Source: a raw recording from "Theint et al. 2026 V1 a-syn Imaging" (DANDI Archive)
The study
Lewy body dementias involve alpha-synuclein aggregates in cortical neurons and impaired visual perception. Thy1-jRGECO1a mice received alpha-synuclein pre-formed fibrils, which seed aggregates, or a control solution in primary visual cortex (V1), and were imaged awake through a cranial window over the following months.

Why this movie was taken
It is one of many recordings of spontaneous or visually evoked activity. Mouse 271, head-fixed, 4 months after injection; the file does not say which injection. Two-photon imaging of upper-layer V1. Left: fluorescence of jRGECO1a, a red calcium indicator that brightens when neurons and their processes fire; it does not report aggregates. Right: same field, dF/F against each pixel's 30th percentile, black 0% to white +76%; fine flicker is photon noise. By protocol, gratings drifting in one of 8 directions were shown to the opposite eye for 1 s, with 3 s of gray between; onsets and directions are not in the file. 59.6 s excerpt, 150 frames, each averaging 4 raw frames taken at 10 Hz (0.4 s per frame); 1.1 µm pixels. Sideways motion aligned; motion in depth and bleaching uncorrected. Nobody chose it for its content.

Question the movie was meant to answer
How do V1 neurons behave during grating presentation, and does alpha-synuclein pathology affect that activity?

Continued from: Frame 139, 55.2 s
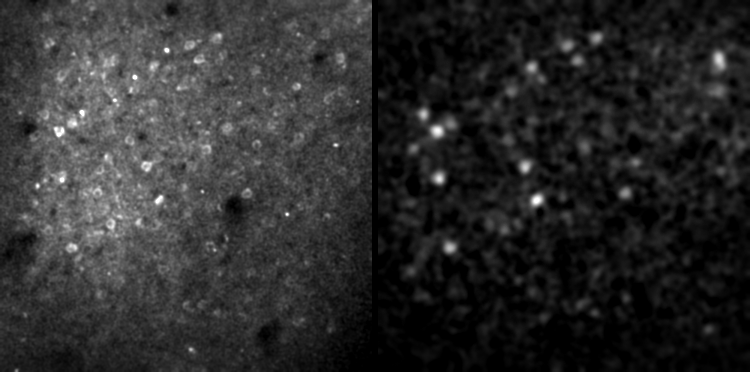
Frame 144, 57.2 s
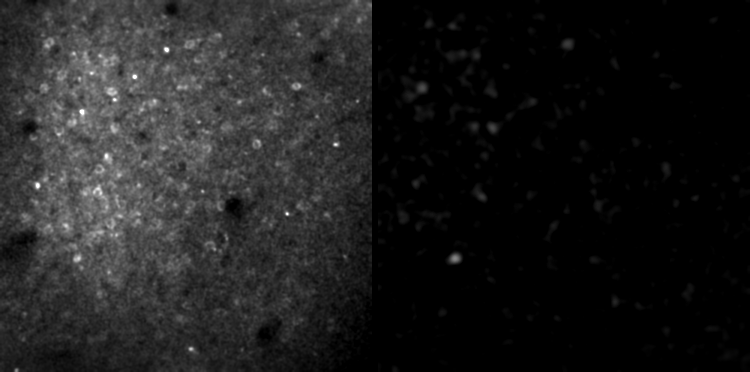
The widespread somatic activity at 55.2 s collapses, while neuropil calcium dips, peaks again on its own and then falls. By 55.6 s most of the cluster beside the small left-hand vessel has faded, and one of the two filled neurons left of the central vessel has dimmed sharply. A different cell nearby and a few upper-right ones briefly rise. By 56.0 s hardly any soma is raised. Ended spike bursts probably explain part of this, but several outlines vanish, other rings sharpen and the far-left spot recovers, so the tissue is probably returning in depth, supporting my earlier caution about 55.2 s.

At 56.4 s an even haze returns to about 6%, as high as at 55.2 s, with few neurons firing strongly. It lies on the 4 s series and is not confined to one part of the field, so a grating-driven input is likely. At 57.2 s the neuropil drops to almost nothing within one frame. Most rings hold their outlines, so ebbing synaptic drive is plausible, though uniform dimming could contribute. One lower-left neuron, already rising at 56.8 s, keeps firing alone. It was also active about 1 s after the 0, 8, 16, 24 and 32 s marks, so it probably responds to the same cycle with a delay rather than to chance local drive.

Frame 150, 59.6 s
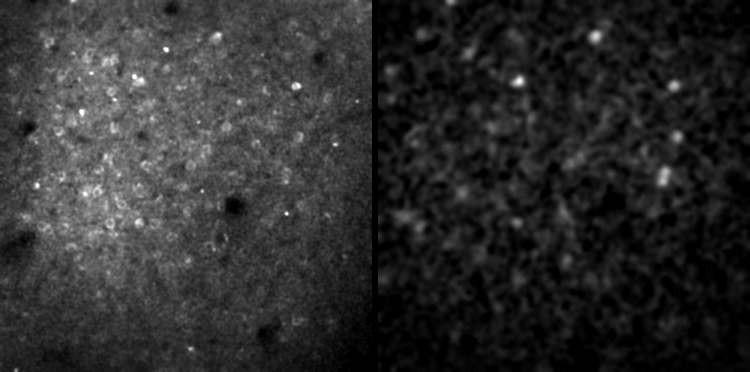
The network leaves near silence and builds into what is probably another episode of shared input as the excerpt ends. The lone lower-left neuron is dark by 57.6 s, as expected when spiking stops and calcium clears, and the neuropil reaches its lowest level of the minute. Hardly any cell is raised until a few left-hand neurons brighten at 58.4 s. Neuropil calcium then spreads across the field over about 0.8 s, weakest at the bottom, and reaches about 7% in the last frame.

Active neurons change within the rise: an upper central one and one left of the central vessel peak at 58.8 s and soon fade. Two upper neurons flare at 59.6 s, when several right-hand cells are also raised. Some of the latter have newly clear rings and the far-left spot dimmed as the rise began, so depth movement probably inflates their gain.

The rise leads into the next expected 4 s peak at 60 s, but the excerpt ends before that peak, or the cell bodies that usually follow it, can be seen. With the even rises at 48.0, 52.4 and 56.4 s it fits the same series, so grating-driven input is likely; arousal tied to each grating remains possible. Nothing here reveals an effect of alpha-synuclein.

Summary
In upper-layer V1, neurons fire when visual, local and state-related input overcomes inhibition; calcium entering during spikes brightens jRGECO1a and is then cleared. Throughout the minute, a few neurons at a time fired strongly, often for under a second, while most stayed near baseline. Some, such as a lower-left neuron at 12.0–12.8 s, stayed active longer, probably by repeated spiking.

Beneath this sparse firing the tissue followed a 4 s rhythm. Neuropil calcium rose close to every 4 s mark, most strongly at 8.0, 12.0, 16.0 and 28.0 s (9–10%) and more weakly later (4–6% from 40 s), and usually sank in between, to near silence at 10.0, 23.6, 34.8, 41.2, 45.6 and 57.6 s. A recurring group of cell bodies then fired about 0.4–1.2 s after the marks, including cells touching the central vessel, left of it, above and right of it, and beside the large left-hand vessel. Other rises, at 10.4, 22.0 and 50.8 s, fell outside the rhythm. Depth movement, probable around 6.8, 10.4, 14.8 and 50.8 s, made cells enter or leave the plane and blurs some apparent recruitment.

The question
The movie largely answers the first part, in outline, and the second not at all. The 4 s spacing matches the grating cycle in all 15 cycles; about 48 of 303 active sites fired preferentially 0.4–1.2 s after the marks, where chance predicts about two. Cells picked from the first half kept the timing in the second. Stable bright spots and sideways motion showed no such rhythm, and a recording of the same mouse facing a black screen lacked it, so displacement or a spontaneous rhythm is unlikely. V1 therefore probably responded to the gratings with shared neuropil input followed by a sparse, recurring set of neurons, although arousal or eye movement evoked by each grating could add to it. Without stimulus times and directions, neither onset latency nor tuning can be measured. With the injection unknown, aggregates unlabelled and no known control animal, nothing here can be attributed to alpha-synuclein.

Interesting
1. Neuropil calcium peaked before the recurring cell bodies did, at 0.0–0.4 s against 0.4–1.2 s of each cycle. Incoming axons and dendrites may be engaged before local cells spike; in other work V1 neuropil responds to gratings more reliably than nearby somata (PMC5519560). The order is clear, the cause moderate, since the neuropil often began rising from 2.8 s and grating onset is unknown. Time-stamped gratings with separate axonal and somatic indicators would test it.

2. Several neurons returned in many cycles: the one left of the central vessel and the one beside the large left-hand vessel in 9 of 15 each. A sharply tuned cell should answer only one or two of eight directions, so these may be broadly tuned, driven by stimulus onset, or driven by arousal. The recurrence is fairly certain, the interpretation weak. Sorting responses by direction with pupil and running records would separate these.

3. Several compact spots stayed bright in nearly every frame with little dF/F change. They may be lysosomal indicator deposits, as shown for jRGECO1a (PMC4846379) and reported in Thy1-jRGECO1a mice (PMC6181368); if so, their number might report protein handling. Their stability is clear, their identity a guess. LAMP1 and phospho-synuclein staining of the same field, compared between injections, would test both.

